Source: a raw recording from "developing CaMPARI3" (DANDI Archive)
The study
CaMPARI is a fluorescent calcium sensor that violet light converts permanently from green to red while calcium is high; it also dims reversibly when it binds calcium. To develop CaMPARI3, CaMPARI1 and candidate variants were expressed in mice with viral vectors and compared by two-photon imaging of the living visual cortex.

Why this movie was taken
It is one of many recordings in that comparison. Living mouse phpV18-3 (P60) expresses CaMPARI1 variant 18 from a retro-orbitally injected PHP.N-capsid virus; 950 nm excitation, about 160 µm deep. It was recorded during visual stimulation, whose type and timing are not stored. Left: fluorescence (darker when calcium rises), fixed contrast. Right: same area, fall below each pixel's 85th percentile in noise units, so dimming is white; faint flickering mottle is noise, and movement, bleaching, stray light or vessel shadows can also show. 150 frames, 0.4 s apart (12 raw frames averaged), 0 to 59.6 s of the clip, smoothed in time and space, with no motion or bleaching correction. Small crop of a larger field; crop and excerpt were placed using the authors' traces, not at random. Scale not recorded; orientation may be rotated or mirrored.

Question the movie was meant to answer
Does fluorescence of this variant change over the clip during visual stimulation, and if so where, when and in which direction?

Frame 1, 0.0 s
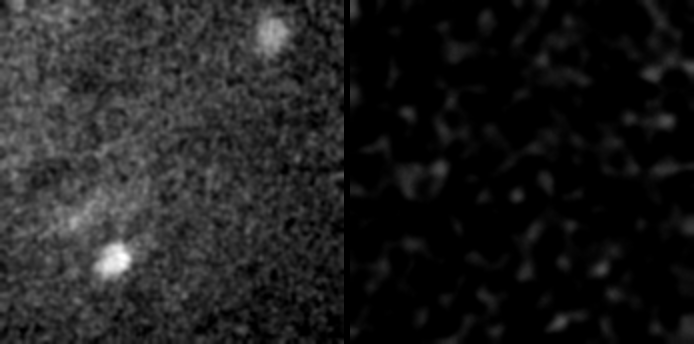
Neurons in the upper layers of the visual cortex, probably layer 2/3 at this depth, carry the CaMPARI1 variant, delivered through the bloodstream by the viral capsid. When visual input drives a neuron to spike, voltage-gated channels admit calcium. The sensor's calmodulin domain binds it and the fluorophore dims, then recovers as pumps and exchangers clear the calcium and the sensor lets go of it. The original CaMPARI1 releases calcium slowly (PMC6202339), so activity should appear as a fall in fluorescence that probably outlasts the spikes by a second or more; this variant's own kinetics are not given. This reversible dimming is separate from permanent photoconversion, which needs violet light. The recording asks whether the variant's dimming is strong enough to report activity in single cells.

Two compact bright bodies, probably neuronal somata, stand out from weakly labelled neuropil. The brighter one lies beside a diffuse streak that may be a dendrite or another cell slightly out of focus. Their different brightness could reflect expression level, focal depth or resting calcium, and one frame cannot separate these.

Both cells seem to be near their bright, low-calcium baseline, because the dimming map shows no soma-shaped signal at either. A faint curved patch near the streak is barely stronger than the scattered noise, so I would not call it activity yet.

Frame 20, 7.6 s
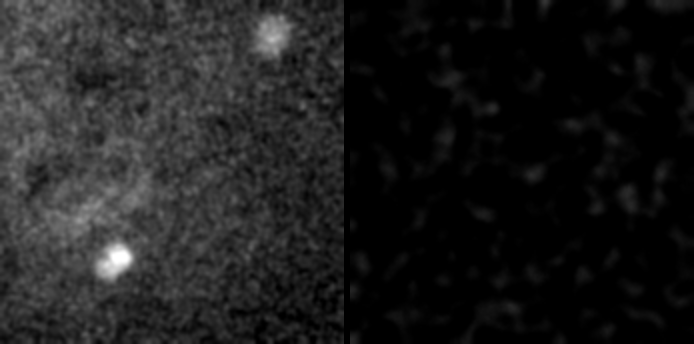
Neither neuron shows a convincing calcium rise over these 7.6 s. The brighter soma loses about 3% of its raw brightness between 4.0 and 5.6 s and regains most of it by 7.6 s, with a faint dimming patch that starts near its upper edge and slides across to the other side. The dimmer soma carries a small spot at about 0.8-1.2 s and again at 2.0-2.8 s. Neither patch fills its cell, and falls of this size are within what photon noise gives for an area as bright as a soma, so I would not read them as spiking. The faint curved patch beside the streak is gone by 1.2 s and does not return, which supports reading it as noise.

This silence has several possible causes. The cells may not prefer the stimulus, or no stimulus may have been shown yet. They may also have fired only a few spikes, admitting too little calcium for this variant to dim above the noise. A steadily raised calcium level would be missed too, because each pixel is compared only with itself.

The neuropil is also steady, within about half a percent. Its dark gaps stay in place, so they are probably structures lacking sensor, such as vessels or unlabelled somata, rather than active sites.

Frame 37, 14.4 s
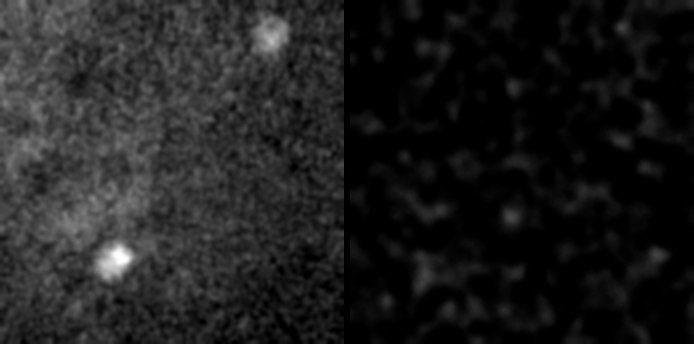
Both neurons still show no clear calcium response. From 8.4 to 9.6 s the brighter soma dims along its lower edge, by about 6%, while its upper edge brightens slightly. Calcium would dim both sides, so the cell has moved a little, about a twentieth of its width, toward its upper side; it is back by about 10.4 s.

The tissue around the cells then changes. Weak dimming patches become denser across the whole field from about 14.0 s, after a quiet map until 13.2 s, and by 14.4 s the neuropil has lost about 1% of its raw brightness. Both somata fall by 2-3% at the same time and the streak beside the brighter cell dims too. Neuropil is a mesh of axons and dendrites from many cells, so a shared volley of visual or arousal-related input could raise calcium in it broadly. However, a slight shift in focal depth or a small drop in collected light would also dim everything together, somata included. The patches follow no cell or process, so I would treat this as a field-wide dip of unknown cause, not yet as activity.

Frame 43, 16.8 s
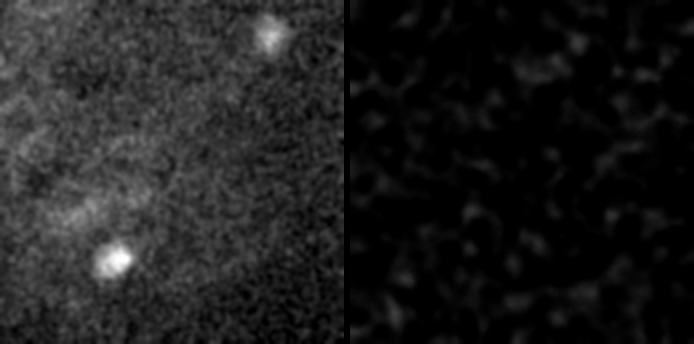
Neither neuron produces a convincing calcium response here, and the neuropil has not returned to its earlier brightness. Both somata regain the 2-3% they lost by about 15.6 s, then slip again by 1-2% at 16.4-16.8 s. The dimming map shows only small specks at the brighter one's edges, first along its lower side and by 16.8 s at its upper side, whereas a spike-driven calcium rise should dim much of the cell body.

The field-wide dip noted at 14.4 s is lowest in the neuropil at about 14.8-15.2 s, eases slightly by 16.0 s and deepens again by 16.8 s, so most of the lost light is still missing. A brief synchronous volley would be expected to decay, but sustained input to fine axons and dendrites could keep calcium raised for this long. A small change of focal plane or collected light would hold it down equally well. The process beside the brighter cell also looks narrower and better defined from 15.6 s, although its shape varies with the noise, and this hints at a changed view. The dip cannot be assigned to synaptic activity.

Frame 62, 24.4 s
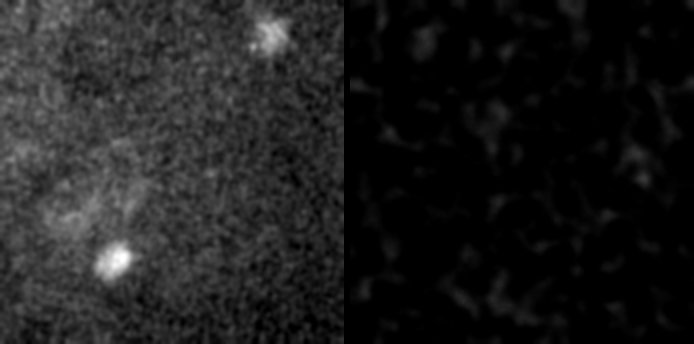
The brighter neuron gives its first soma-wide candidate, but a brief and weak one. At 23.2-23.6 s its brightness falls by about 4% within 0.8 s, upper and lower sides together, and a dimming patch covers about two-thirds of the cell body at 23.6 s. The patch shrinks at 24.0 s and is nearly gone by 24.4 s. A small calcium rise would look like this, because calcium spreads through the cytoplasm, and neither the dimmer cell nor the neuropil dips with it. However, the cell had just brightened by about 2%, so part of the fall is a return, and noise on a cell this bright could occasionally give a step that large. The patch also forks beyond the membrane. One such event cannot be told from noise.

Earlier, from 18.8 to 21.2 s, this soma dims only along its lower-left edge while its upper edge brightens, which again means a small shift rather than calcium. The field-wide dip lasts until about 18.4 s, and the neuropil is back to its earlier level by 19.2-19.6 s, having been low for about 5 s. The diffuse structure beside the cell breaks from a streak into fainter, curved strands by 24.4 s without a matching dimming patch, so noise or small focal shifts through overlapping processes probably explain its form. The dimmer neuron shows no convincing response.

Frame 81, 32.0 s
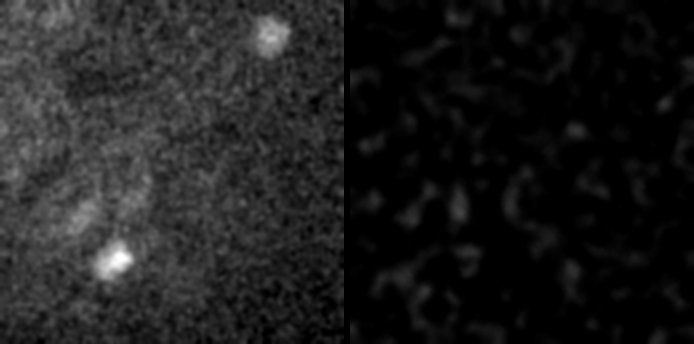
Both neurons stay near their bright, low-calcium baseline for most of this interval. The brighter soma then loses about 2% between 31.2 and 32.0 s as a small, faint dimming patch appears over its upper half. The patch does not fill the cell body and is no stronger than patches in the surrounding neuropil. A somatic calcium rise should spread through most of the cytoplasm, so this is probably noise unless it grows and persists. The dimmer soma fluctuates by 2-3%, lowest near 26.8 s, without a patch that fills it.

The diffuse structure beside the brighter cell separates into two strands by 32.0 s. The clearest dimming nearby lies in the gap between the strands and along their outer edges, rather than on the strands. Calcium entering these processes should dim the processes themselves, so a slight focal shift or noise fits better than dendritic activity. The mottle also thickens briefly at 26.8 s and then thins without following any cell. Neither soma fades progressively, so bleaching over this interval appears slight.

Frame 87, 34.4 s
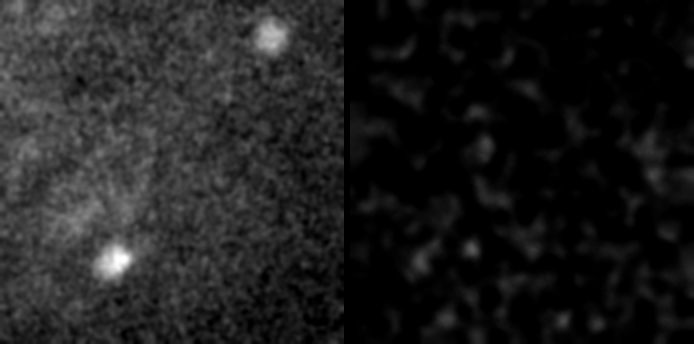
The brighter neuron gives its longest candidate so far, but not a convincing calcium response. The faint patch noted at 32.0 s covers nearly half of the soma by 32.4-33.2 s, while the cell body loses about 3% of its raw brightness compared with 31.2 s. The patch then contracts to the cell's upper edge and is still bright there at 34.4 s, when the lower side has largely recovered.

Calcium from a burst of spikes should spread through the soma and dim most of it, and the first second of this signal comes closer to that than an edge effect does. The fall is still within the range noise produces on a cell this bright, and the later half is confined to one margin while the soma sits slightly lower than before. A tiny shift of a bright cell against darker neuropil would dim one edge in just this way. The neighbouring strands also blur into one haze by 34.4 s, with only faint dimming over them. A weak, partly sampled calcium rise followed or overlaid by a small shift remains possible.

The dimmer neuron shows nothing similar; it brightens by 2-3% towards 34.4 s.

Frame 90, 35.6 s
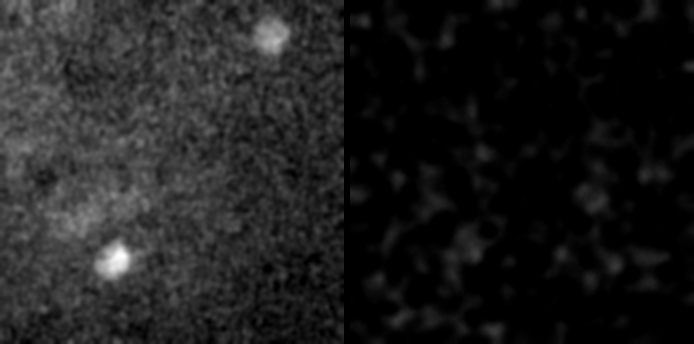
The brighter neuron's candidate signal weakens and spreads without becoming a clear calcium response. The spot on its upper edge fades from 34.4 s, and at 35.2-35.6 s only weak dimming remains, now thinly covering about half of the soma or more and continuing into the tissue between it and the haze. The cell is again about 3% below its earlier brightness, with both sides slightly low. Spike-driven calcium should spread through the cytoplasm in this way, so a small rise is possible. But the dimming is barely above the mottle, within the noise expected for so bright a cell, and it does not stop at the membrane. Noise with a slight shift in position or focus is the safer reading.

The neighbouring haze re-forms as a slanted band with only scattered dimming, so it gives no sign of coordinated dendritic activity. The dimmer neuron falls by 2-3% from its brief peak at 34.4 s, but it ends no lower than its usual level and the dimming map shows no soma-shaped patch, so I would not call that a calcium rise.

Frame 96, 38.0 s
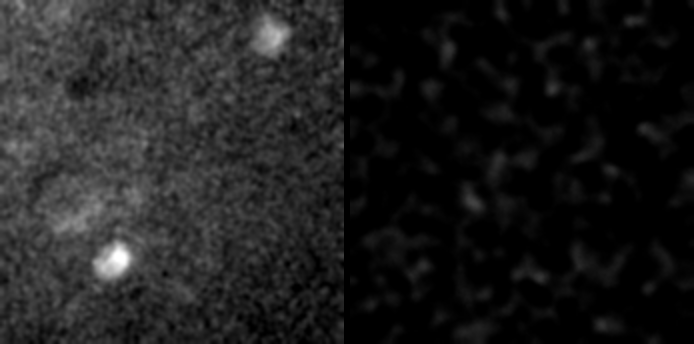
The brighter neuron's candidate signal ends here without becoming a calcium response. The patch above its soma persists through 36.0 s, breaks into fragments by 36.8 s and is essentially gone by 37.2 s, while the cell body stays bright throughout. The dimmer neuron also gives no soma-shaped dimming, so its slight faintness at 35.6 s was not the start of a calcium rise.

A small new patch forms beside the haze from about 37.2 s and strengthens by 38.0 s. It lies mainly where the slanted band is splitting into two parts, so a changing view of overlapping processes, or noise, fits better than calcium entering one dendrite.

The tissue suggests a slight focal shift: one sensor-poor gap near the haze fades, another farther away darkens, and a faint possible process appears below the brighter soma. The gaps are therefore less fixed than I first noted, although noise alone could produce some of this.

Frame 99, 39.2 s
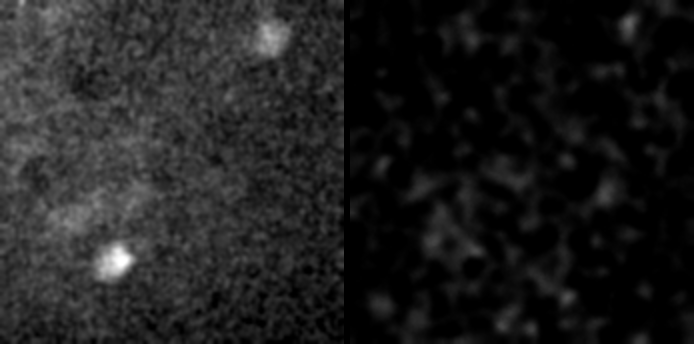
The whole field dims again, and the dimmer neuron gives its clearest candidate so far within that change. The mottle thickens from 38.4 s until, at 39.2 s, it is denser than in the dip at 14.4 s. The haze beside the brighter cell loses nearly 2% and reaches its lowest level so far, with dimming patches lying over and beside it. The dimmer soma falls by about 2% to its lowest level so far; its patch begins at the upper edge by 38.8 s and reaches the centre at 39.2 s, covering over a third of the cell. This could be the start of a weak calcium rise, and the wider dimming could be a volley of input reaching many fine processes.

Movement is at least as likely. Both somata sit slightly lower than a second earlier, both dim at their upper edges, and the brighter one's lower side hardly changes. Calcium should have spread through each soma, whereas a shared shift dims the same margin in both. A changed focal view would also take light from the haze and the neuropil together. The sizes are close to the noise for areas of this brightness, so neither cause is established.

The earlier patch beside the haze fades by 38.8 s, and the faint possible process below the brighter soma also disappears, so neither was a lasting feature.

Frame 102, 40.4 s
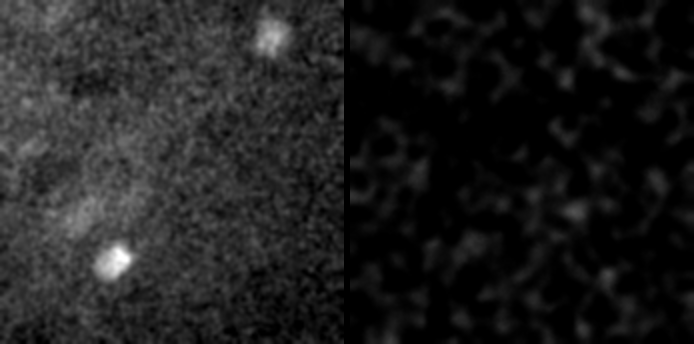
The dimmer neuron's candidate signal ends without becoming a clear calcium response. The patch that reached its centre is still strong at 39.6 s, has faded by 40.0 s, and by 40.4 s its soma is largely unmarked and has regained about half of what it lost. The tissue around it now dims more than the cell, by 2-3%. A spike-driven rise should have filled the cell body and left its surroundings alone, so noise or a slight shift remains the better explanation.

In the brighter neuron, dimming stays weak and confined to the upper part of the soma and the tissue beside it, while its lower side stays bright. The neighbouring haze recovers fully by 40.4 s, within little more than a second of its lowest point. Calcium clearance could be that fast, but so could a return of focus.

The neuropil elsewhere does not recover. The mottle is still dense across the field at 40.4 s, and the clearest patch, between the two cells, lasts from 39.6 s. No visible soma or process lies there, so the field-wide dip continues without pointing to any active site.

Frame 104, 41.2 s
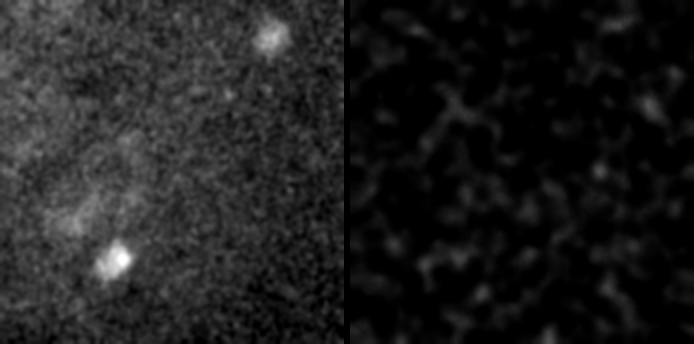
Neither neuron shows a clear cell-wide calcium rise by 41.2 s, and the neuropil remains dim. In the brighter cell, the faint spot on its upper edge gives way from 40.8 s to a weak band reaching from the upper part of the soma into the tissue beside it, with a loss of under 1% from the cell as a whole. Calcium diffusing through the cytoplasm should lower fluorescence across the body and would not continue past its margin, so a slight shift or noise fits better.

Weak dimming returns along the dimmer neuron's upper edge at 41.2 s, but most of its soma stays unmarked. That its margin dims again so soon weakens any reading of the 39.2 s patch as the start of a calcium response.

The neuropil patch between the cells fades by 41.2 s, so it gives no evidence of lasting local activity, although the mottle across the field stays about as dense as at 39.2 s. A faint branched patch appears elsewhere in the neuropil, but no visible process matches it; its dendrite-like shape is probably smoothed noise.

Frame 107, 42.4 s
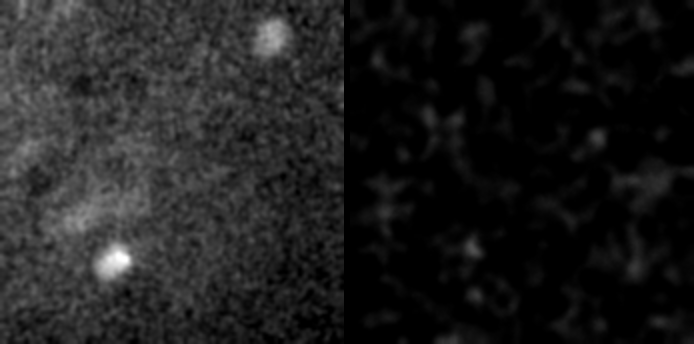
The field-wide dip peaks and then lifts. At 41.6 s the mottle is the densest so far and the neuropil is at its lowest level so far, about 1% below its bright level; by 42.4 s roughly half of that has returned. The brighter neuron falls with it, to nearly 4% below its own bright level at 42.0 s. Dimming covers much of its upper half at 41.6 s, then contracts to a small spot on the upper edge by 42.4 s, when both sides of the soma are still slightly low.

A shared volley of input with a weak somatic response would fit that order. So would a sideways shift of the tissue: the neuropil pattern is displaced for about a second around 41.6 s, and one edge of the soma carries most of the signal. The dimmer neuron changes little, its upper-edge dimming fading by 42.0 s, so it gives no support for a common drive. The fall in the brighter cell is also within the noise expected for its brightness.

The haze beside the brighter cell re-forms as a smoother, brighter band, which argues against calcium entering those processes. Nearby, a sensor-poor gap darkens again and faint dimming overlaps it. Tissue with little sensor has little calcium signal to give, so a slightly changed view fits better. The branched neuropil patch breaks into fragments, supporting the reading of it as noise.

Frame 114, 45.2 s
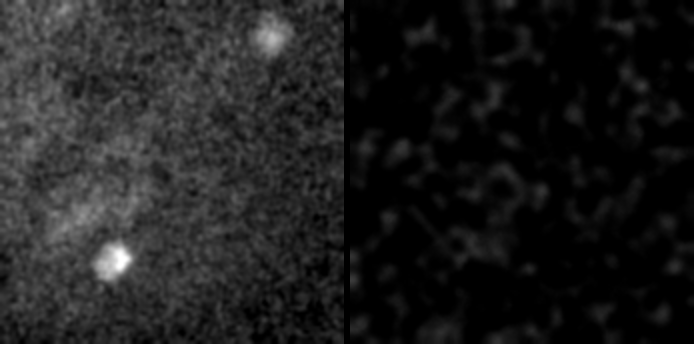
Neither neuron shows a convincing cell-wide calcium rise through 45.2 s. The spot on the brighter soma's upper edge, still present at 42.4 s, nearly vanishes by 43.2 s as the cell regains almost 2%. A new patch forms just above that margin by 44.0 s, grows through 44.8 s and spreads into the adjoining tissue by 45.2 s. The soma loses only about 1% over the same time and its body is never filled by dimming. Calcium entering during spikes should dim the cytoplasm at least as clearly as the tissue outside, so another small shift fits better, with noise contributing.

The dimmer neuron falls by about 2% between 43.2 and 44.0 s and stays low to 45.2 s, with thin, broken dimming over parts of its soma that settles along the upper edge. The change is within noise for its brightness, and the brighter cell does not follow it closely, so it is weak evidence for a response in this cell and none for a shared one.

The haze breaks from a continuous band into fainter strands, while two sensor-poor gaps near it lose contrast, which also suggests a changed focal view. Dimming follows the strands poorly, so dendritic calcium entry is not supported. Weak mottle becomes more widespread after 44.0 s, but it stays faint and patchy.

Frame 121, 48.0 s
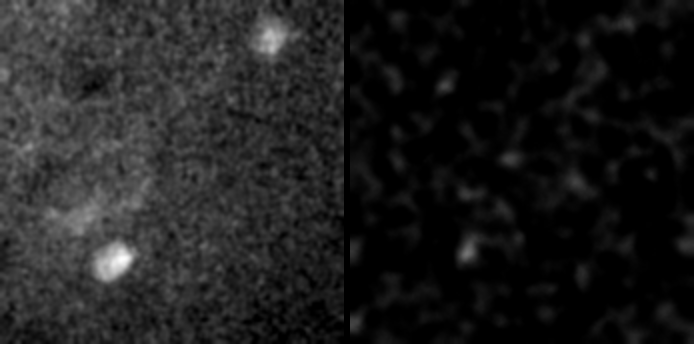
The two neurons now move together, and that accounts for the strongest signal in the clip so far. The dimming around the brighter soma's upper margin contracts from a weak band at 46.0 s to a compact spot at 46.4 s, peaks at 47.2-47.6 s and lengthens along that edge by 48.0 s. The upper part of the cell is then 7-8% below its bright level, while its lower side is only about 2% down. The dimmer neuron, far away, does the same: at 47.2-48.0 s its upper edge is 6-7% down while its lower edge brightens by 2-3%. Both somata have shifted toward their lower sides by a few percent of their width.

Calcium diffusing through a soma should dim both sides, and two cells would not each confine it to the same margin. A small shared displacement of the tissue against the fixed pixel baselines explains both cells at once, including the brightened edge. A weak calcium rise hidden beneath the shift cannot be excluded, since the brighter soma as a whole is about 1% lower than at 45.2 s.

The neighbouring haze fades, then re-forms by 48.0 s as a compact patch and a short strand, while a sensor-poor gap darkens again, consistent with a changed view. The mottle thins by 46.4 s before new scattered patches form, so no field-wide volley developed.

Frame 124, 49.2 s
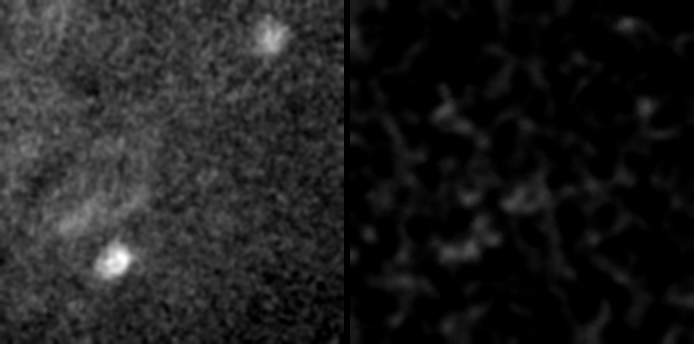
The brighter neuron's local signal spreads outward without becoming a cell-wide calcium rise. The spot on its upper edge weakens slightly after 48.4 s. By 49.2 s it has broadened into a band along that margin, with fragments in the tissue between the soma and the haze, while the lower side of the cell stays within about 1% of its bright level. Calcium diffusing from the edge should fill the cytoplasm instead of extending past the membrane, so a small shift plus noise remains the better explanation.

The dimmer neuron keeps the matching patch along its own upper edge throughout, with its lower edge still slightly brightened, and both somata remain displaced in the same direction. The shared shift therefore persists, which favours movement over independent firing. The haze re-forms as a slanted band and a sensor-poor gap loses contrast, consistent with a changed view.

Neuropil patches strengthen below that gap and between the cells by 49.2 s, as weak mottle becomes more widespread. They match no visible process, so synaptic input is possible but unproven.

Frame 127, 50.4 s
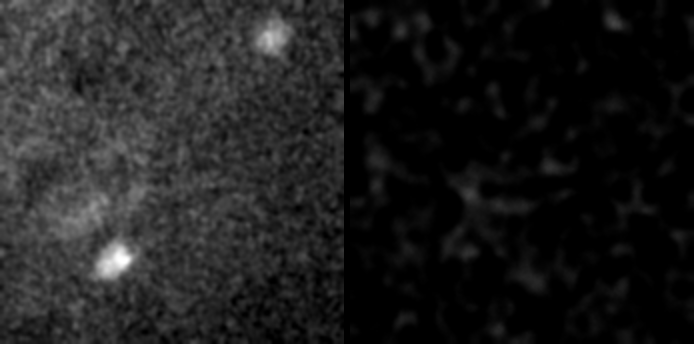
Both neurons remain near their bright, low-calcium baseline, and the latest weak signals subside without becoming a response. The brighter neuron's marginal band holds through 49.6 s, weakens at 50.0 s and is only a faint remnant by 50.4 s, while its cell body stays bright throughout. Calcium clearance could end a signal this quickly, but no preceding cell-wide dimming shows that calcium had risen, so a small shift or noise still fits better. The dimmer neuron keeps a faint spot at its upper edge, with most of its soma unmarked.

In the neuropil, the patch between the cells becomes compact at 49.6 s and fades to a thin band by 50.4 s, and the one below the sensor-poor gap is already nearly gone at 49.6 s. The overall mottle thins, giving no support for a field-wide input volley. A faint branched pattern remains near the haze, centred roughly where its strands separate. It traces no visible process, so its dendrite-like form is probably smoothed noise or a changed focal view.

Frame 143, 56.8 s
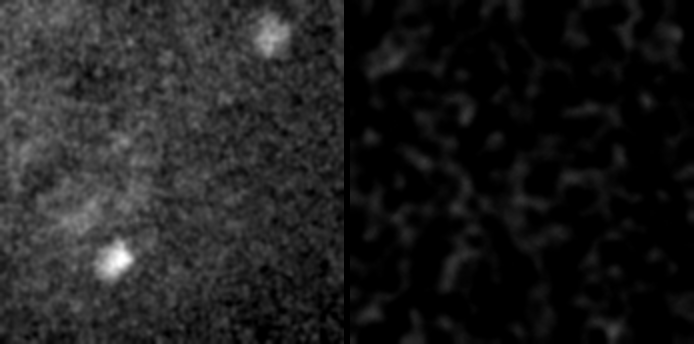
Neither neuron shows a convincing cell-wide calcium rise between 50.4 and 56.8 s. The brighter neuron's upper margin dims at 53.6 s, is nearly unmarked at 54.8 s, dims again at 55.6 s, and by 56.8 s only a weak strip remains, now mainly along its left side. At 53.6 s the upper part is about 7% below its bright level while the lower side is about 2% above it, and the same contrast returns near 55.2 s. Separate calcium transients could come and go at this pace, but none would brighten the opposite side, so small shifts plus noise fit better. By 56.4-56.8 s both sides are low and the cell is 2-3% below its level at 54.8 s, a fall within its noise.

The dimmer neuron has a spot at its upper edge at 52.4 s and a faint strip over part of its soma at 56.8 s. Neither fills the body, and neither coincides with the brighter cell's clearest dimming, so a shared shift does not explain every patch and noise probably contributes.

The haze alternates between a slanted band and fainter fragments. It dims by about 1% around 52-53 s, too little to stand out from areas of the same size elsewhere, so dendritic calcium entry remains unsupported. Weak mottle spreads by 56.8 s, but it is too patchy to indicate a field-wide input volley.

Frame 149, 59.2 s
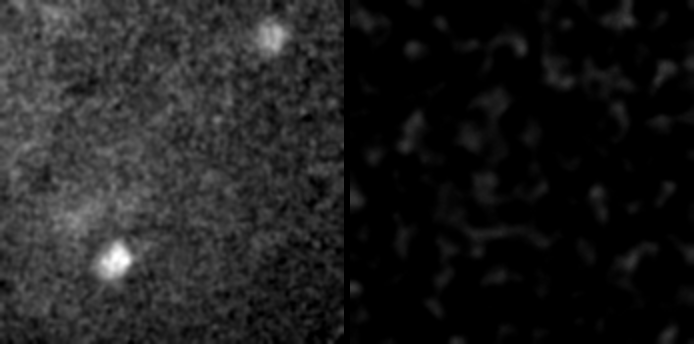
Both neurons end the clip near their bright, low-calcium baseline. The brighter cell's upper edge dims once more from 57.2 s, spreads a little beyond the membrane, stays marked through 58.4 s and breaks up by 58.8 s; its lower side is hardly changed when the upper edge is dimmest. The dimmer neuron carries a patch at its own upper edge over the same time, from 57.2 s and still faintly at 59.2 s, with most of its soma unmarked. Calcium from spiking should have reached most of each cytoplasm, and both cells dim along the same margin as they drift slightly toward their lower sides, so slight movement fits better.

A hook-shaped patch in the neuropil is clearest at 57.2-57.6 s and dissolves by 58.4 s. It matches no visible process, so noise is more likely than local calcium entry. The mottle then thins before new scattered patches appear at 59.2 s, which argues against a lasting field-wide input volley.

Across the clip, this crop gives no convincing calcium response in either cell. That does not show the variant is insensitive: the neurons may have been weakly driven or silent, or their dimming too small to detect. The neuropil is within about half a percent of its starting level, which suggests little bleaching.

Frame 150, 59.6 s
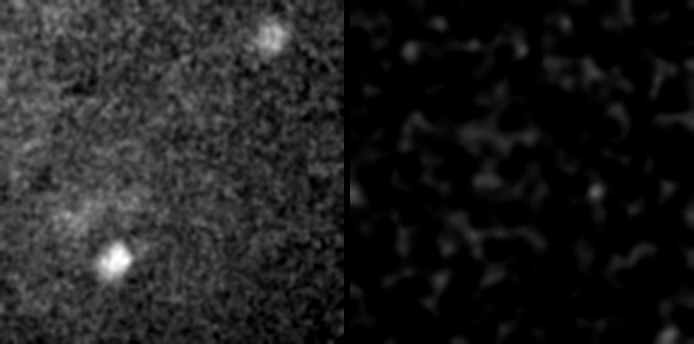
Neither neuron changes its calcium state in this last step. Both somata keep their brightness, and the dimming map leaves both cell bodies largely unmarked, with only faint traces near their upper edges. The sensor in each therefore still appears mostly near its bright, low-calcium level.

In the neuropil, weak patches merge into a ragged band away from both somata, and a compact spot strengthens slightly to one side of it. Calcium entering fine axons or dendrites could dim tissue locally, but no visible process follows either shape, and the change is no larger than the flicker seen throughout. Noise is more likely, and the clip ends before persistence or recovery could be tested.

The crop thus ends without a convincing stimulus-related change in either direction. Weak drive, sparse firing or dimming too small to detect all remain possible, and without stimulus timing they cannot be separated here.

